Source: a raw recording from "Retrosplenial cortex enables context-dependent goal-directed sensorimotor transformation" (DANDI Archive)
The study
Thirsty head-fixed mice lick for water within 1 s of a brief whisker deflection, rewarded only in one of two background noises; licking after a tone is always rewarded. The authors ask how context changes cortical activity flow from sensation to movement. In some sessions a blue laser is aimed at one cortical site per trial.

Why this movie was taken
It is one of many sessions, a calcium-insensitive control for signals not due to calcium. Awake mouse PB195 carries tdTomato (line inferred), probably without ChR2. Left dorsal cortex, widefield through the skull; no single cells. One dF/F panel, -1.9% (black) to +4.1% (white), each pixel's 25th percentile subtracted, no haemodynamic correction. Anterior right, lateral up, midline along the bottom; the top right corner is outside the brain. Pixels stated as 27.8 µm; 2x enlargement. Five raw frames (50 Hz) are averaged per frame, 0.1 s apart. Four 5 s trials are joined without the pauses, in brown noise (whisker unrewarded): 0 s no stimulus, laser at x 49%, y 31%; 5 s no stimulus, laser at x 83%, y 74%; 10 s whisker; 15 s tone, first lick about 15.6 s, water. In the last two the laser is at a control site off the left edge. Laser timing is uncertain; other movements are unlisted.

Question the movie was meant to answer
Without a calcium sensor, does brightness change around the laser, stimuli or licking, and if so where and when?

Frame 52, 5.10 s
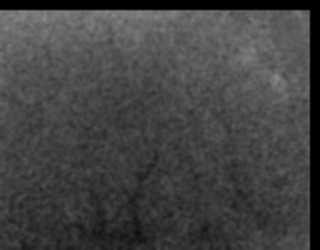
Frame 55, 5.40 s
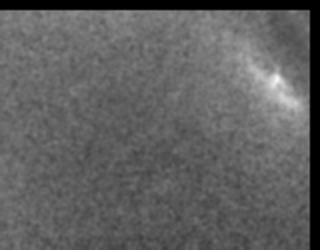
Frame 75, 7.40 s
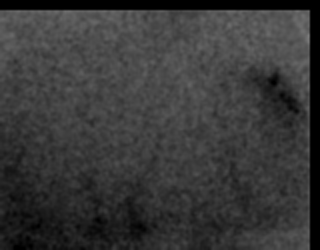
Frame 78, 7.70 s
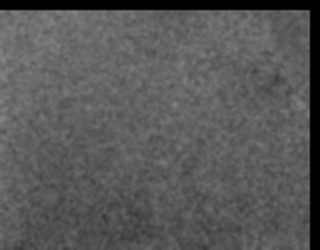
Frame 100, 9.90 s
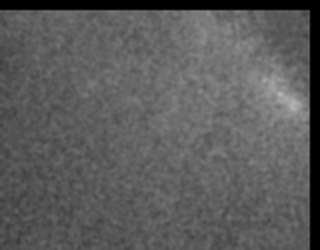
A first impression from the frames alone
The same cortical veins switch from dark to bright lines after the tone and lick. Seen: the middle and frontal veins are dark against cortex at 5.1, 10.0-10.2 and 12.6 s. The same courses are bright from about 17.1-17.6 s to 19.9 s, with no dark flank that would show sideways shift, and through opposite states of the brain margin. Known: tdTomato excitation and emission are absorbed by haemoglobin, and oxy- and deoxyhaemoglobin absorb differently. Inference: the dark state is fuller veins, or veins closer to focus. The bright state, which builds over about 0.5 s and lasts over 2 s, is venous blood absorbing less, probably more oxygenated. If so, a red structural fluorophore read out venous oxygenation vessel by vessel. Smaller veins or a depth change remain possible.

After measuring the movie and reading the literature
Brain veins brighten, probably as their blood changes
In a mouse whose brain glows with a dye that does not sense nerve activity, three large surface veins turn from slightly dark to clearly bright lines after a tone and lick, most likely because the blood in them absorbs less light, though similar brightening also occurs without licking.

Three vessels running laterally from the midline change sign against neighbouring cortex in this calcium-insensitive mouse. The observation holds in 3 of 3 veins: relative to their own median they are 0.15-0.31% darker in the named dark frames and 0.37-0.83% brighter from 17.5 s. Shifted masks show nothing comparable, the lines hold their course, and no opposite-sign flank appears, so a sideways slide is not the cause. The percentile reference does not create the reversal, and averaging five raw frames cannot create a state lasting seconds, though it may hide jitter.

What is not shown is the cause. Volume and oxygenation cannot be separated with one excitation band (563/9 nm) and one emission band (645/110 nm), and vessel widths are blur-limited. Body movement was not listed.

The title also needs narrowing. The same 3 veins are weakly bright at 0.3-1.8 s and 6.2-6.8 s without a lick. Dark frames are brief and follow whole-cortex dips, and stray light divided by vessel darkness could explain part of that weak state. Veins are bright in 4 of 4 lick trials over three movies, and in two PB195 clips 3 lick trials end bright while 5 no-lick trials do not. But session 14270 has bright veins for most of 15 s with no lick response recorded. Movement or arousal is the likelier trigger; that is inference.

A blood origin is favoured at about 75%. Vein contrast departs from the cortex mean late in the clip and, in 14287, stays bright while cortex darkens. A frontal segment, perhaps an artery, moves oppositely beyond control patches in 6 of 8 trials. It fails in 2, and in 14270, where it was selected, it does not beat controls, so this is supporting evidence only. Brain movement clearly contributes at 15.1-17 s, and a focus component remains possible.

The timing argues against oxygenation alone. Near-sinus brightening is present by 15.3 s, before the recorded lick, too early for blood transit. Rapid emptying fits: large draining veins lose total haemoglobin at locomotion onset (PMC11931294). Oxygenated outflow may add at 17-20 s, since locomotion raises HbO-HbR (PMC6893036), but it is untested here.

In the passages retrieved, the source paper does not discuss vessels. Haemodynamic modulation of inert fluorophores is known (PMC12119086). What remains new is the setting, not the mechanism. Its use is as a caution for uncorrected red imaging beside the midline, including retrosplenial cortex.

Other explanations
Shares are judgements for the main cause of the late bright state; rivals 1 and 2 lie inside the haemodynamic 75%.

1. Pure oxygenation (first reader): about 15%. The 17-20 s timing suits it; the near-sinus rise by 15.3 s, before the recorded lick, is too early for blood transit. Untested spectrally.

2. Pure volume loss: about 30%. Fast onset and published HbT drop suit it; that paper also reports a later HbT rise, which a bright state to 5 s does not match. A mixture of 1 and 2: about 30%.

3. Focus, tilt or depth change: about 15%, and likely contributing at 15.1-17 s. Blur would make dark vessels look brighter; it predicts dark flanks, which are at most 0.03, but broad shallow flanks could be lost in the baseline fit. Veins stay bright through opposite margin states (-1.7 at 17.3 s, +1.6 at 19.4 s).

4. Additive light divided by lower vessel F0: about 7% for the bright state. For the weak dark state it is not excluded: slope 0.21 against cortex mean fits it.

5. Sideways motion, including jitter within the five averaged frames: about 3%.

6. Splices: 5.0 and 10.0 s are trial joins, but dark frames also occur at 3.6, 7.4 and 12.6 s inside trials.

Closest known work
Nearest: PMC11931294 (Results and other passages opened). Same vessel class, large pial veins draining to the sagittal sinus in awake head-fixed mice; total haemoglobin falls rapidly at locomotion onset, before arteries fill. Differs: reflectance spectroscopy, running, and a later HbT increase. What is left as new here is only the setting: an inert red fluorophore, lick trials, and a bright state lasting to the end of the 5 s trial.

PMC12119086 (passages opened): blood volume and oxygenation modulate calcium-insensitive GFP signal in awake mice. Differs: green, mainly two-photon.

PMC6893036 (passages opened): locomotion raises HbO-HbR in frontal and limb cortex. Differs: by region, not per vein.

PMC4181491 (abstract only): dural vessels constrict during locomotion.

PMC11177117 (passages opened): red indicator with haemoglobin reflectance; retrieved passages say nothing on veins changing sign.

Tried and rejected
- Sideways shift: centroids and flanks, rejected.
- Noise: shifted mask and shifted templates, rejected for the bright state and the main dark frames.
- 25th-percentile reference creating the sign: rejected, both signs remain against the median in 3 of 3 veins.
- Whole-field scaling: explains part of the first 15 s, not the late state.
- Strict link to tone and lick: rejected.
- Opposite-sign artery as a general rule: narrowed. 6 of 8 trials beat control patches; the 14270 correlation is circular and within controls.
- Width as a test of volume: inconclusive.
- Averaging: five raw frames per frame could hide fast jitter; it cannot create a state lasting over 2 s, but could blur the onset by 0.1 s. Four trials of one session are an excerpt, so rates cannot be given.
- Raw 50 Hz and two-wavelength data were unavailable.

